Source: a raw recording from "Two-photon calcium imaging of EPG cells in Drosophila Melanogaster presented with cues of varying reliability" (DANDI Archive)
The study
The authors ask how the reliability of direction cues shapes the head-direction signal in Drosophila, and how cues are combined and learned. Head-fixed flies walk on an air-supported ball during volumetric two-photon imaging, with a bright stripe and/or wind as cues.

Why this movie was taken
It is one of many recordings across flies and cue conditions, not chosen for what it shows. Adult female fly 65 (60D05/GCaMP7f) sees a bright stripe rotating in open loop, independent of her turns; its speed, direction and position are not in the file. EPG (compass) neurons are imaged in the protocerebral bridge, which runs across the frame; each half maps the full circle of directions. GCaMP7f brightens with calcium. Top: fluorescence, mean of 12 planes. Bottom: rise above each pixel's 20th percentile in the clip, more smoothed; leftover brain movement also shows there. 138 frames, 0-29.88 s, about 0.22 s apart, two volumes averaged per frame; rigid in-plane motion correction only, no bleaching correction; depth is lost. Scale not recorded; view rotated, perhaps mirrored. Heading, sampled each second to 27 s: about 309 degrees cumulative by 15 s, nearly constant 15-18 s, 338 at 20 s, 244 at 27 s.

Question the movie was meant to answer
How, if at all, does EPG activity across the bridge change over time while the stripe rotates independently of the fly's turns?

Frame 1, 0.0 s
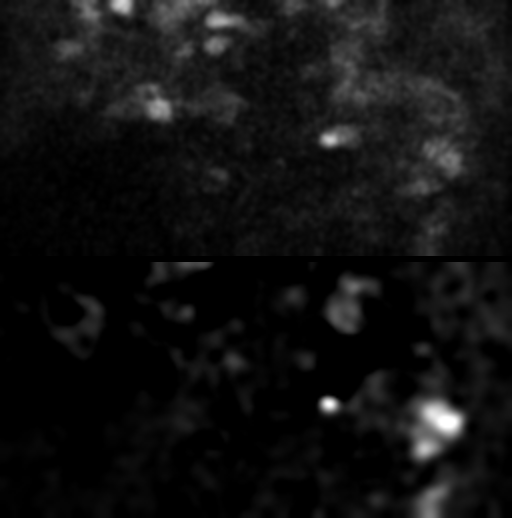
EPG neurons are the fly's compass. Their dendrites tile the ring-shaped ellipsoid body, and their axons reach the protocerebral bridge imaged here, ordered by preferred direction. From other work, recurrent excitation and broad inhibition hold one bump of activity on the ring, which appears as one copy in each half of the bridge. Turning signals shift the bump through the P-EN neurons [PMC5440168], while visual ring neurons anchor it to landmarks through plastic inhibitory synapses [PMC12724720]. Normally these cues agree. Here the stripe moves regardless of the fly's turns, so the bump could follow the stripe, follow her turning, or compromise.

The compass cannot be read yet. GCaMP7f seems strongly raised in a cluster beyond the outer part of one half, with a small hot spot nearer the midline, but the whole bridge is out of its usual place and depth, and another recording of this fly opens with almost the same picture. This is therefore probably tissue and focus settling as the scan starts, not a bump. The opposite half has bright structures but little rise above its own baseline, so no second copy is evident either.

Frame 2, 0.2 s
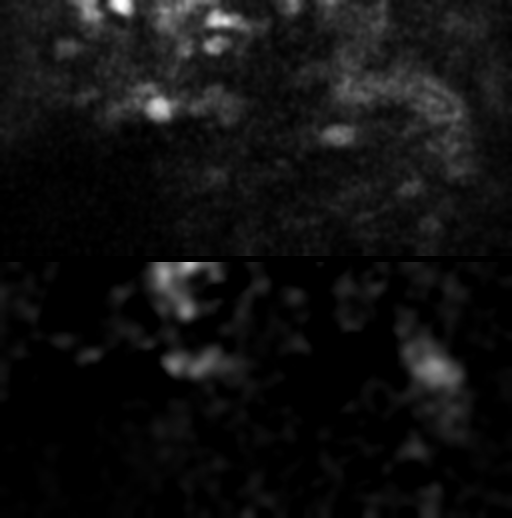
EPG activity now has a readable, though uncertain, position. As the tissue settles, the cluster and hot spot from the first frame disappear, and a weaker GCaMP7f peak sits on the outer arm of the arch, a few glomeruli in from its end. A modest rise has also appeared in the inner part of the opposite half. In EPG maps, outer glomeruli on one side share directions with inner ones on the other, so these two rises could be the two copies of one bump.

This is not evidence of movement. The loss of the outer cluster in 0.2 s is quicker than GCaMP7f should decay and is best explained by brain and focus settling, not by a bump travelling inward or by a turn. The pairing of matching directions across the halves favours real activity here, but the tissue is still shifting, and another recording of this fly shows similar rises at the same moment. A shared starting direction or the same settling could explain that.

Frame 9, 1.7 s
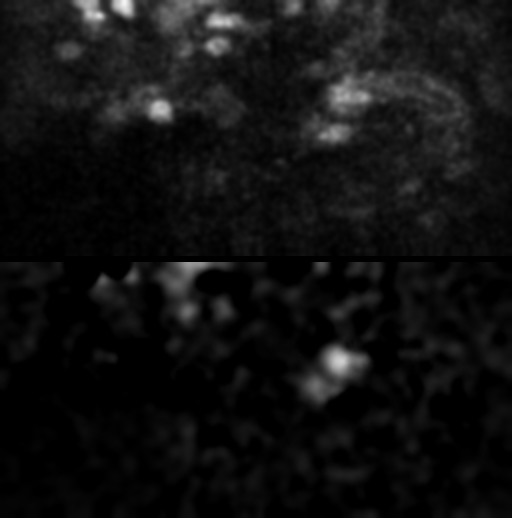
The EPG bump appears to relocate by fading at one place and rebuilding at another. The peak holds on the outer arm of the arch until about 0.7 s, then both it and the inner rise in the opposite half fade by 0.9 s. Calcium next rises at the innermost end of the arch, from about 1.1 s, then beside it, where GCaMP7f is now strongest. The middle of the arch does not light up in sequence.

Because outermost and innermost glomeruli encode neighbouring directions, this could be a wrap across that seam followed by outward movement, but no clear outermost peak was seen. A jump is equally plausible, with recurrent excitation building a new bump while inhibition suppresses the old one. Settling of the tissue at the start of the scan could also have exaggerated the early outer rise. Her heading rises about 30 degrees in the first second and then falls slightly, less than this shift, so the stripe or internal dynamics may have contributed. The opposite half shows no clear matching copy, but its outermost part, where the partners of the innermost directions should lie, is in tissue too dim to read.

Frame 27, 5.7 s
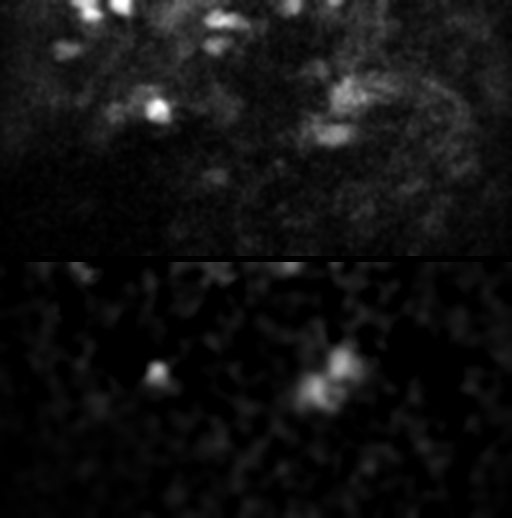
The EPG bump has settled. For about 4 s, activity stays in the two innermost sites of the same arch, much longer than GCaMP7f takes to decay, so these neurons are probably still firing, sustained by recurrent excitation while inhibition quiets the rest. The outer of the two sites leads until about 2.6 s, the innermost strengthens by 2.8-3.1 s, both weaken near 3.7 s with the innermost nearly lost, and then they recover to similar strength. This back-and-forth fits a bump wavering between neighbouring directions, though brain movement could shift the balance.

Her heading rises about 85 degrees in this stretch, nearly two glomeruli, yet the bump makes no such net shift. Most of the turn, 56 degrees, comes between 2 and 3 s, just as the innermost site gains, so turning signals through P-EN neurons may have nudged the bump inward before something else, perhaps the stripe, drew it back. In the opposite half, a compact spot rises by 5.7 s. It could belong to the second copy, but its small size and constant brightness leave another neurite or movement possible.

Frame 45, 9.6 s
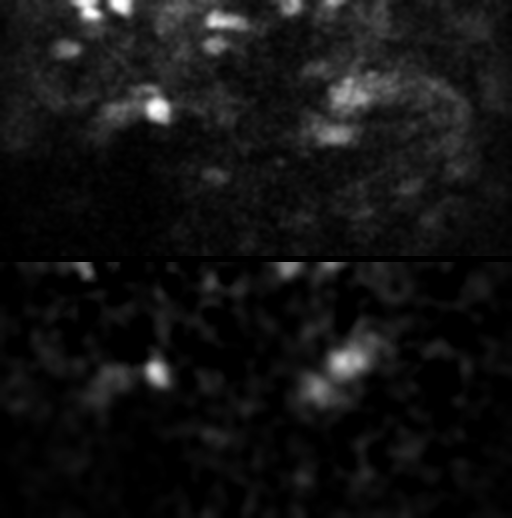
The EPG bump stays held at the inner end of the same arch, wavering between neighbouring directions instead of travelling. The outer of the two sites leads at 6.3 s, and activity spreads slightly outward by 7.0 s. The innermost site leads at 7.6 s and, after a brief return of the outer one near 8 s, dominates from 8.3 to 9.2 s, before the outer one regains the lead by 9.6 s. Recurrent excitation probably sustains the bump while weak or conflicting inputs nudge it, though small brain movements could also shift the balance.

Since 1.7 s, her heading has risen by roughly 120 degrees, nearly three glomeruli, so the bump is not following her turning one-to-one over this whole stretch. The inward lean after 8 s does follow a 41-degree rise in heading, so turns may still push the bump briefly. It shows no steady rotation that would suggest stripe tracking either, but stripe speed is unknown.

In the opposite half, the compact spot stays bright while the bump wavers, making it a less likely second copy. A faint, broader rise farther out, weak at 7.0 s and clearer at 9.6 s, is a better candidate, since outer glomeruli there pair with inner ones here.

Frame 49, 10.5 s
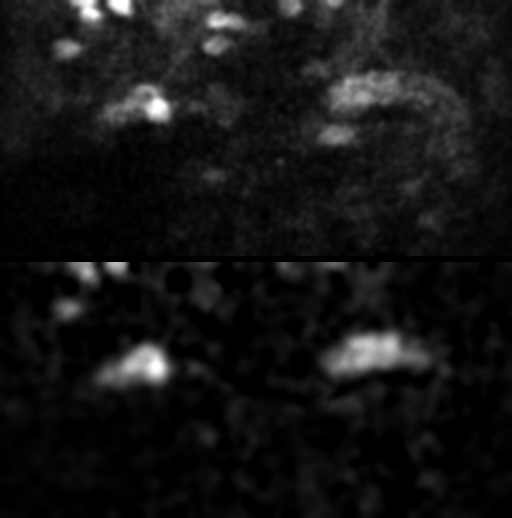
The EPG bump has left the inner end of its arch and is shifting outward, with a matching copy now clear in the opposite half. By 9.8 s the innermost site is fading as calcium spreads into the next stretch of arch. Both halves dim at 10.0 s, perhaps from brain movement, then a stronger, broader band builds farther out while the innermost rise is almost lost.

In the opposite half, the faint outer rise strengthens and extends toward the midline, joining the compact spot. Outward on one side and inward on the other is what one bump rotating around the ring should produce, so this supports the second-copy idea and makes movement alone an unlikely explanation.

The shift is about one glomerulus or a little more, roughly 45-70 degrees, in 0.9 s. Her heading barely changes on balance, falling 19 degrees between 9 and 10 s and rising again by 11 s. A small turn acting through P-EN neurons could have started the shift, in the sense opposite to the inward lean during earlier rising heading, but it is too small to account for all of it. The stripe acting through ring neurons, or internal drift, could supply the rest. The greater strength suggests firmer drive, though focus may contribute.

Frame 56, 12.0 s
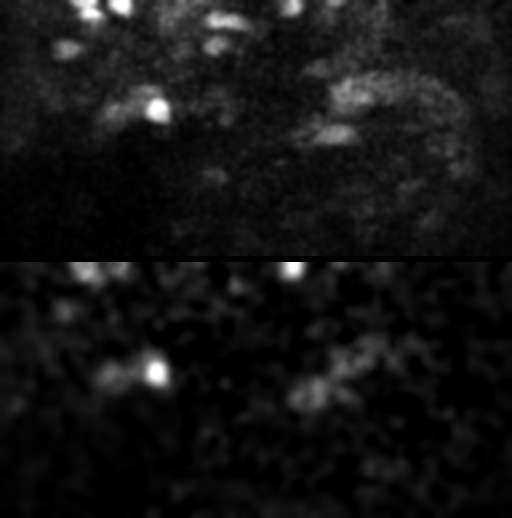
The EPG bump edges farther outward, then weakens and swings back during the fly's fastest turn so far. GCaMP7f stays strong until 10.9 s, then by 11.3 s it dims and stretches outward along the arch, while the opposite copy concentrates near its compact spot. By 11.8 s the outward tail is gone and the innermost site starts to rise. By 12.0 s the arch has faded to a thin trail and the innermost site is about as strong, though both are weak. The opposite half loses activity beside the compact spot and keeps a patch farther out, as one bump rotating backward should produce.

The bright spot barely follows this exchange, so the earlier suggestion that the copy joined it is doubtful.

The backward swing spans up to two glomeruli, about 90 degrees, while her heading rises 77 degrees between 11 and 12 s. Rising heading also accompanied the inward lean at 2-3 s, so a turn acting through P-EN neurons is the best candidate here. The reversal also makes the outward shift look like an excursion rather than the start of steady rotation. Brain movement in depth could contribute to the dimming.

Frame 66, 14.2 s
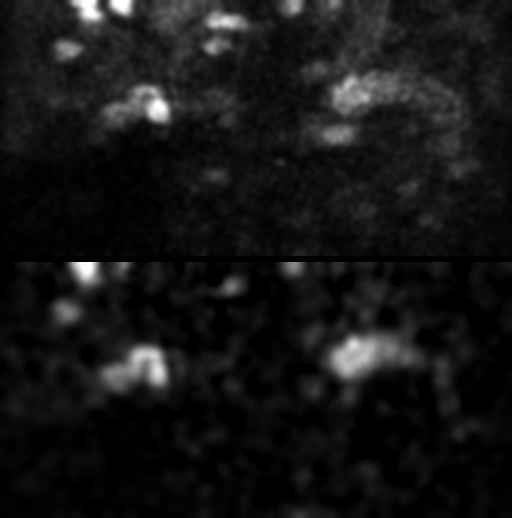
The EPG bump finishes its backward swing, then rotates outward again and strengthens. GCaMP7f peaks at the innermost site at 12.4 and 12.6 s, the next site leads by 13.1 s, and activity spreads outward from 13.7 s until the innermost rise is almost gone at 14.2 s. In the opposite half, a faint outer patch returns at 13.1 s, strengthens, and extends inward. This is the same opposed pattern as the earlier excursion, so one bump moving coherently is more likely than brain movement. That copy had vanished at 12.4 s, however, so it was weaker evidence for the backward swing than I suggested.

The compact spot's rise lessens while the neurites beside it brighten, further separating it from the copy.

The outward shift is a little over one glomerulus in about 1.1 s. Her heading is still rising as the backward swing ends, by 43 degrees between 12 and 13 s, but falls slightly, by 8 degrees, between 13 and 14 s as the bump moves outward. The end of the inward push from turning may have released the bump, but so small a turn cannot have driven it this far through P-EN neurons. The stripe, through ring neurons, or internal drift is a better candidate.

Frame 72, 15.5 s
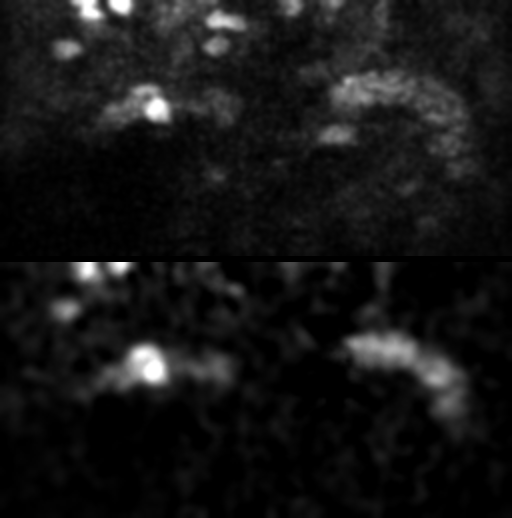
The EPG bump keeps rotating, outward along its arch and inward in the opposite half, and broadens as it goes. In the arch, GCaMP7f first leads near the inner end with a faint outward tail. The tail gains strength from 14.8 s, and by 15.5 s the inner end has faded while activity runs through the middle into the outer arm. In the opposite half, the outer patch weakens as a new rise appears toward the midline from 15.0 s. Unlike the relocation before 1.7 s, neighbouring directions are recruited in sequence, as expected when a bump is pushed around the ring.

The shift is perhaps one to two glomeruli, and its clearest step comes after 15 s, when her heading is nearly constant. Her heading rose 38 degrees between 14 and 15 s, but rising heading accompanied inward swings near 3 and 12 s, so that turn has the wrong sense to explain this movement even if calcium lags. That favours the stripe, acting through ring neurons, or internal drift. The broader, dimmer bump could reflect weaker anchoring or averaging during movement. The compact spot's rise recovers as the copy reaches it, so my separation of the two is less secure.

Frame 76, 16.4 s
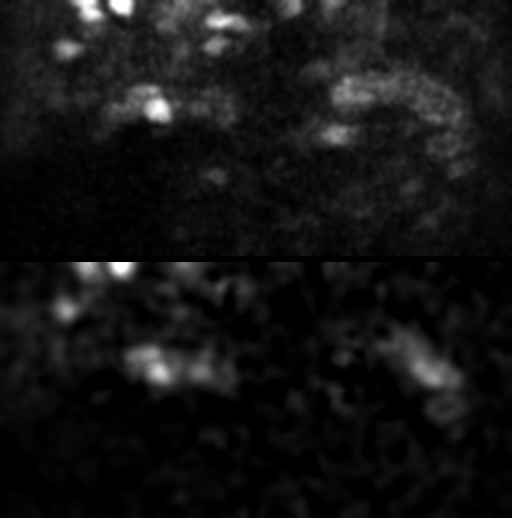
The EPG bump advances a little farther, then narrows and weakens. In the arch, GCaMP7f strengthens through the middle and outer arm by 15.7 s. The inner part then fades, leaving the peak on the outer arm by 16.1 s. In the opposite half, the outer tail is lost as activity strengthens toward the midline, again the opposed movement of one rotating bump. The real advance is mostly early, since afterwards the trailing edge decays while the peak barely moves.

The shift, up to about one glomerulus, comes while her heading is nearly constant, and calcium lag becomes a less likely explanation as it continues. This strengthens the case for the stripe acting through ring neurons, although spontaneous drift remains possible.

By 16.4 s both copies are dimmer. In other work, EPG activity falls when flies stop moving, so reduced turning may contribute. The compact spot and a cell-body-like structure outside the bridge also dim, so a small focus change is possible.

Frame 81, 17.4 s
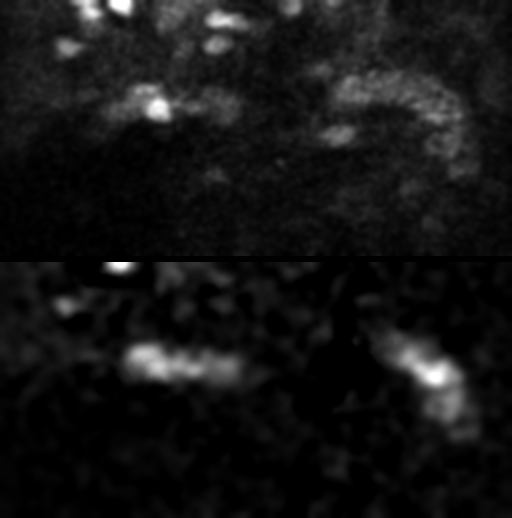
The EPG bump regains strength and widens around the position it had reached, rather than moving on as a whole. In the arch, GCaMP7f spreads into the outermost stretch by 16.6 s, while the peak stays on the outer arm and brightens through 17.4 s. In the opposite half, activity fills in toward the midline, but its outer part also stays strong. The new activity lies on the leading side of both copies, yet the trailing directions do not fall silent, so the centre has probably shifted by less than a glomerulus.

Her heading is still nearly constant, so a turn-driven P-EN push is unlikely. The stripe, through ring neurons, could be recruiting the next directions while recurrent excitation maintains the old ones, though spontaneous drift remains possible. The recovery without turning weakens my suggestion that reduced turning caused the dimming at 16.4 s. Cell-body-like structures outside the bridge do not brighten with it, which argues against a general gain in signal, though not against a small focus change.

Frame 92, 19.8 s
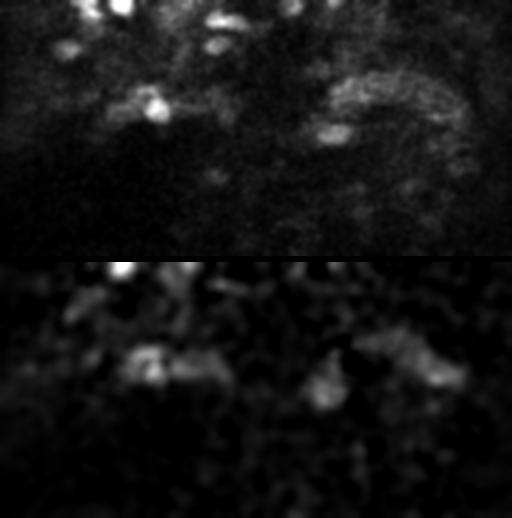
The EPG bump holds its direction for about 2 s, then weakens abruptly. Until 19.4 s, GCaMP7f stays high on the outer arm of the arch and across the matching stretch of the opposite half. The outermost stretch strengthens around 18.3-18.8 s and eases again, so the bump wavers without travelling. Recurrent excitation probably sustains it. A stripe turning steadily should have pulled it onward if she were tracking it, so this pause weakens my case for the stripe driving the earlier advance.

By 19.8 s both copies are much dimmer, the outermost activity is nearly gone, and the innermost site rises. That site neighbours the outermost directions, so the bump could be crossing the seam; but a backward swing or a competing second peak is also possible, and the opposite copy shows only a slight loss toward the midline. Her heading is flat until 19 s and has risen 30 degrees by 20 s, so renewed turning coincides with the loss. Rising heading accompanied the inward swing near 12 s, so turning would favour the backward swing. The arch and innermost site also look slightly displaced, so brain movement could explain part of this sudden change.

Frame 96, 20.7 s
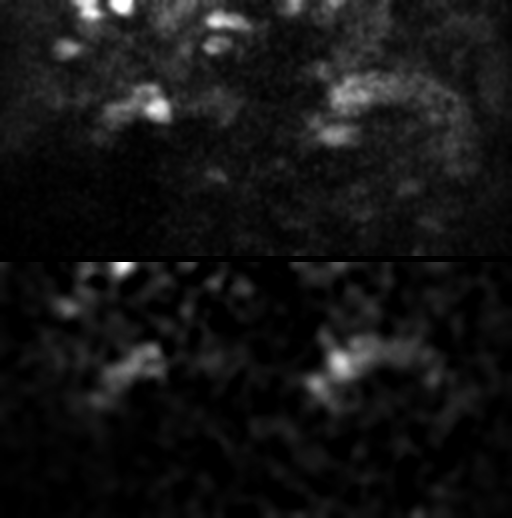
The EPG bump has swung backward, inward along its arch and outward in the opposite half. At 20.1 s GCaMP7f rise spans the arch from its inner part to the outer arm, with the innermost site bright. The outer arm then fades while the inner end gains, and by 20.7 s the site beside the innermost leads. In the opposite half, the stretch toward the midline empties by 20.3 s as activity extends outward. These opposed shifts favour a backward swing over the seam crossing I considered, and make brain movement alone unlikely. Because the innermost site rose before the arch beside it filled, the bump may have partly rebuilt there rather than slid smoothly.

The strongest point ends about four glomeruli inward of where it was held until 19.4 s, though activity is spread widely in between. Her heading rises 30 degrees between 19 and 20 s, the sense that accompanied inward swings before, so P-EN input could have started the swing but is far too small for all of it. It then falls 41 degrees by 21 s, so turning does not explain the later part. A stripe turning steadily one way could not alone drive both this swing and the opposite advance near 15 s if the bump simply tracked it.

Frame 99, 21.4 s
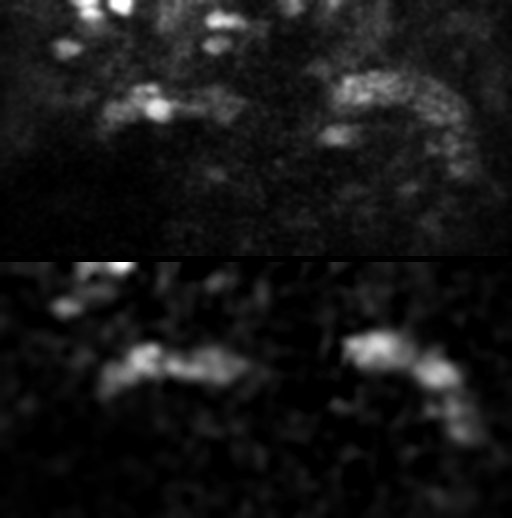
The EPG bump reverses again and sweeps outward along its arch, so the backward swing was an excursion lasting about a second. At 20.9 s GCaMP7f still leads near the inner end. By 21.2 s the innermost rise is nearly gone and activity fills the inner and middle arch. By 21.4 s it peaks farther out, with a second peak on the outer arm and a tail into the outermost stretch. In the opposite half, activity extends toward the midline between 21.2 and 21.4 s, the matching shift expected of one rotating bump.

Activity now covers most of both halves. Trailing directions may still hold decaying calcium, or two nearby peaks may briefly coexist before inhibition selects one.

The centre moves perhaps one to two glomeruli in half a second. Her heading falls 41 degrees between 20 and 21 s and 20 more by 22 s. Falling heading has the right sense, since rising heading accompanied the inward swing near 12 s, so P-EN input after that turn could contribute. The movement is faster than the sampled turning, so a brief quick turn, the stripe or internal drift must also be considered.

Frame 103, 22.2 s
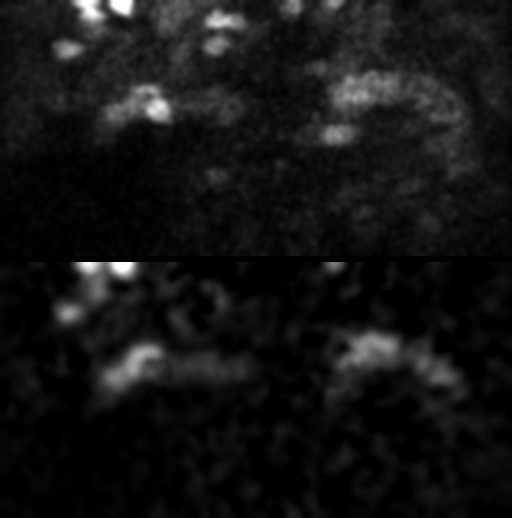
The EPG bump resolves its broad state in favour of the trailing directions, narrowing and shifting backward again. At 21.6 s GCaMP7f still covers most of both halves. By 21.8 s the outer arm of the arch and the midline part of the opposite half are fading together, while the outer part of that half strengthens. At 22.0 s activity is concentrated in the inner to middle arch and around the outer cluster opposite. These losses match the same directions, so inhibition probably suppressed the leading flank while recurrent excitation sustained the other. The outward sweep I described at 21.4 s was therefore a transient broadening more than a completed rotation.

The centre moves back by perhaps one glomerulus. Her heading falls 20 degrees between 21 and 22 s, the sense that went with outward movement just before, so turning through P-EN neurons does not readily explain this return. Competition within the ring or the stripe is more likely.

By 22.2 s both copies dim without moving much. Cell-body-like structures outside the bridge stay bright, which suggests weaker EPG drive, though slight brain movement may contribute.

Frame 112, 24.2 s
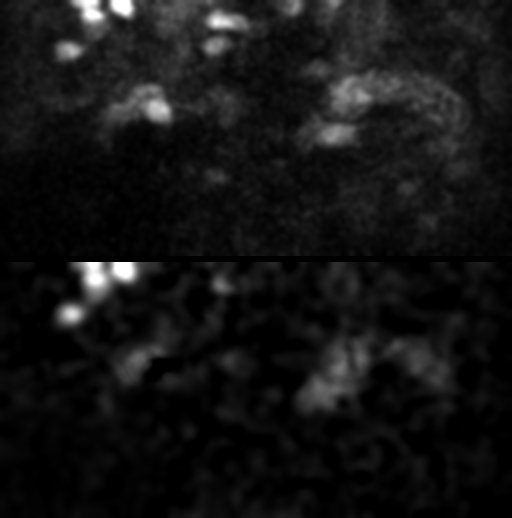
The EPG bump holds its direction for about a second, then loses its compact shape and fades. GCaMP7f recovers in the inner to middle arch by 22.7 s and peaks there through 23.1 s, with the outer cluster opposite still active, so the dimming at 22.2 s was brief. By 23.6 s activity flattens along the arch, adding the innermost site, and at 24.0 s the outer arm and innermost site stand out on either side of a weakened middle. At 24.2 s both halves are dim and the inner end leads slightly.

The opposite copy stays near its outer cluster and gains nothing clear toward the midline, so this is not one bump rotating coherently. The flattening coincides with a sharp turn: her heading rises 26 degrees by 23 s, then falls 52 degrees by 24 s, the largest fall of the record. A fast reversal that conflicts with the stripe may have pushed the bump outward, as the outer-arm rise would suggest, without inhibition selecting a single peak. That cause is a guess from timing. Cell-body-like structures outside the bridge stay bright, arguing against general signal loss, but brain movement could exaggerate the sudden final change.

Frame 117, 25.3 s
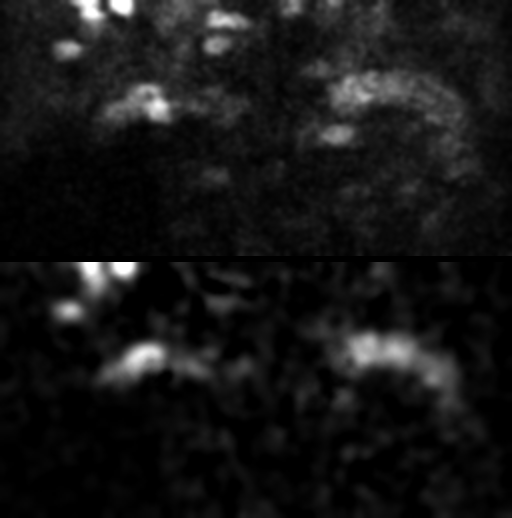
The EPG bump re-forms into one strong, coherent peak, mostly where it was before the collapse. At 24.4 s the two inner sites of the arch lead weakly. By 24.6 s GCaMP7f spreads through the middle, with a faint outer-arm rise, and by 24.9 s the inner to middle arch dominates. The innermost site then fades, leaving a band from the inner arch to the outer arm at 25.3 s. Recurrent excitation has probably rebuilt this peak while inhibition silenced the innermost rival.

In the opposite half, the outer cluster brightens in place from 24.6 s and a weaker tail reaches toward the midline from 25.1 s. The recovery is therefore mainly regained strength, with an outward shift in the arch of perhaps one glomerulus. Her heading falls only 13 degrees between 24 and 25 s. That has the sense of earlier outward shifts but is small, so the stripe or internal dynamics probably contribute. Cell-body-like structures outside the bridge change little, arguing against a general signal gain.

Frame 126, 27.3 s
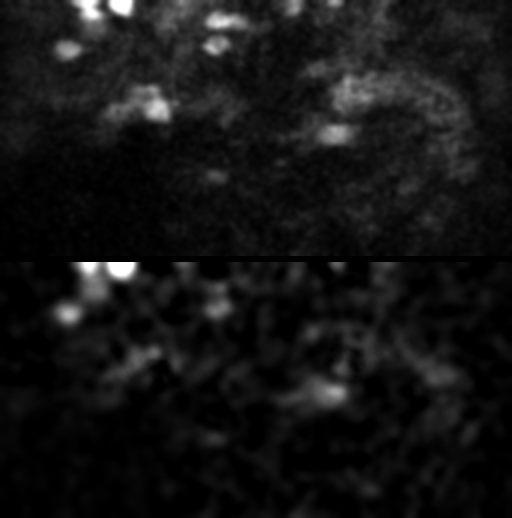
The EPG bump rotates outward along its arch, then loses strength as calcium rises at the innermost site. GCaMP7f stays broad over the inner to middle arch until 26.0 s. By 26.2 s the inner part fades while the outer arm gains, and in the opposite half activity extends toward the midline, the matching shift that was weak at 25.3 s. The shift is perhaps one glomerulus. Her heading falls 8 degrees by 26 s and rises 14 by 27 s, so she turns too little to drive it, and the stripe or internal dynamics remain better candidates.

From 26.6 s the innermost site strengthens while the outer arm is still active, and by 27.3 s it leads as both halves nearly fade. Since it neighbours the outermost directions, the bump may be crossing the seam, as I considered at 19.8 s. A rival peak is equally possible, because the opposite half loses its midline activity without showing a clear new copy. The first of this rise lies on a constantly bright neurite beside the innermost site, so movement or focus could contribute at the start. Cell-body-like structures stay bright, so general signal loss is unlikely.

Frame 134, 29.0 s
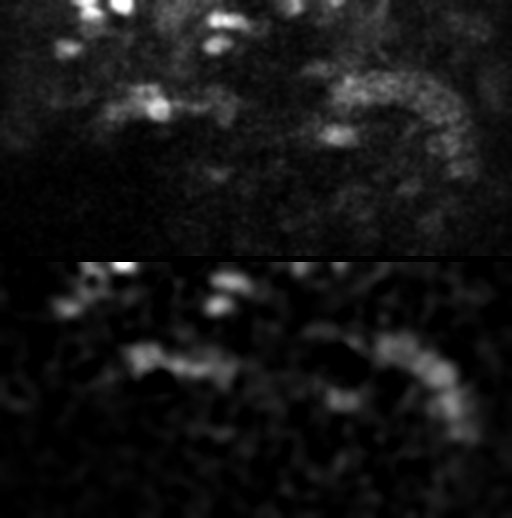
The EPG bump settles at the inner end of its arch for about 1.5 s, then relocates abruptly. From 27.5 s GCaMP7f holds at the innermost site and in the arch beside it. A faint outward tail at 28.4 s is lost by 28.8 s, and the opposite half shows only a weak, intermittent rise in its outer part. So the innermost rise at 27.3 s began a stable new peak, though a seam crossing and a rival taking over remain equally possible.

By 29.0 s activity runs from the middle of the arch to its outermost stretch, while the opposite copy extends strongly toward the midline. Matching directions in both halves argue for a real relocation of perhaps two or more glomeruli. Within 0.2 s, a jump to a newly excited peak is more likely than smooth rotation. The innermost signal falls faster than GCaMP7f decay readily allows, and structures shift slightly, so brain movement probably exaggerates the switch. Heading was not sampled after 27 s, so a turn cannot be excluded.

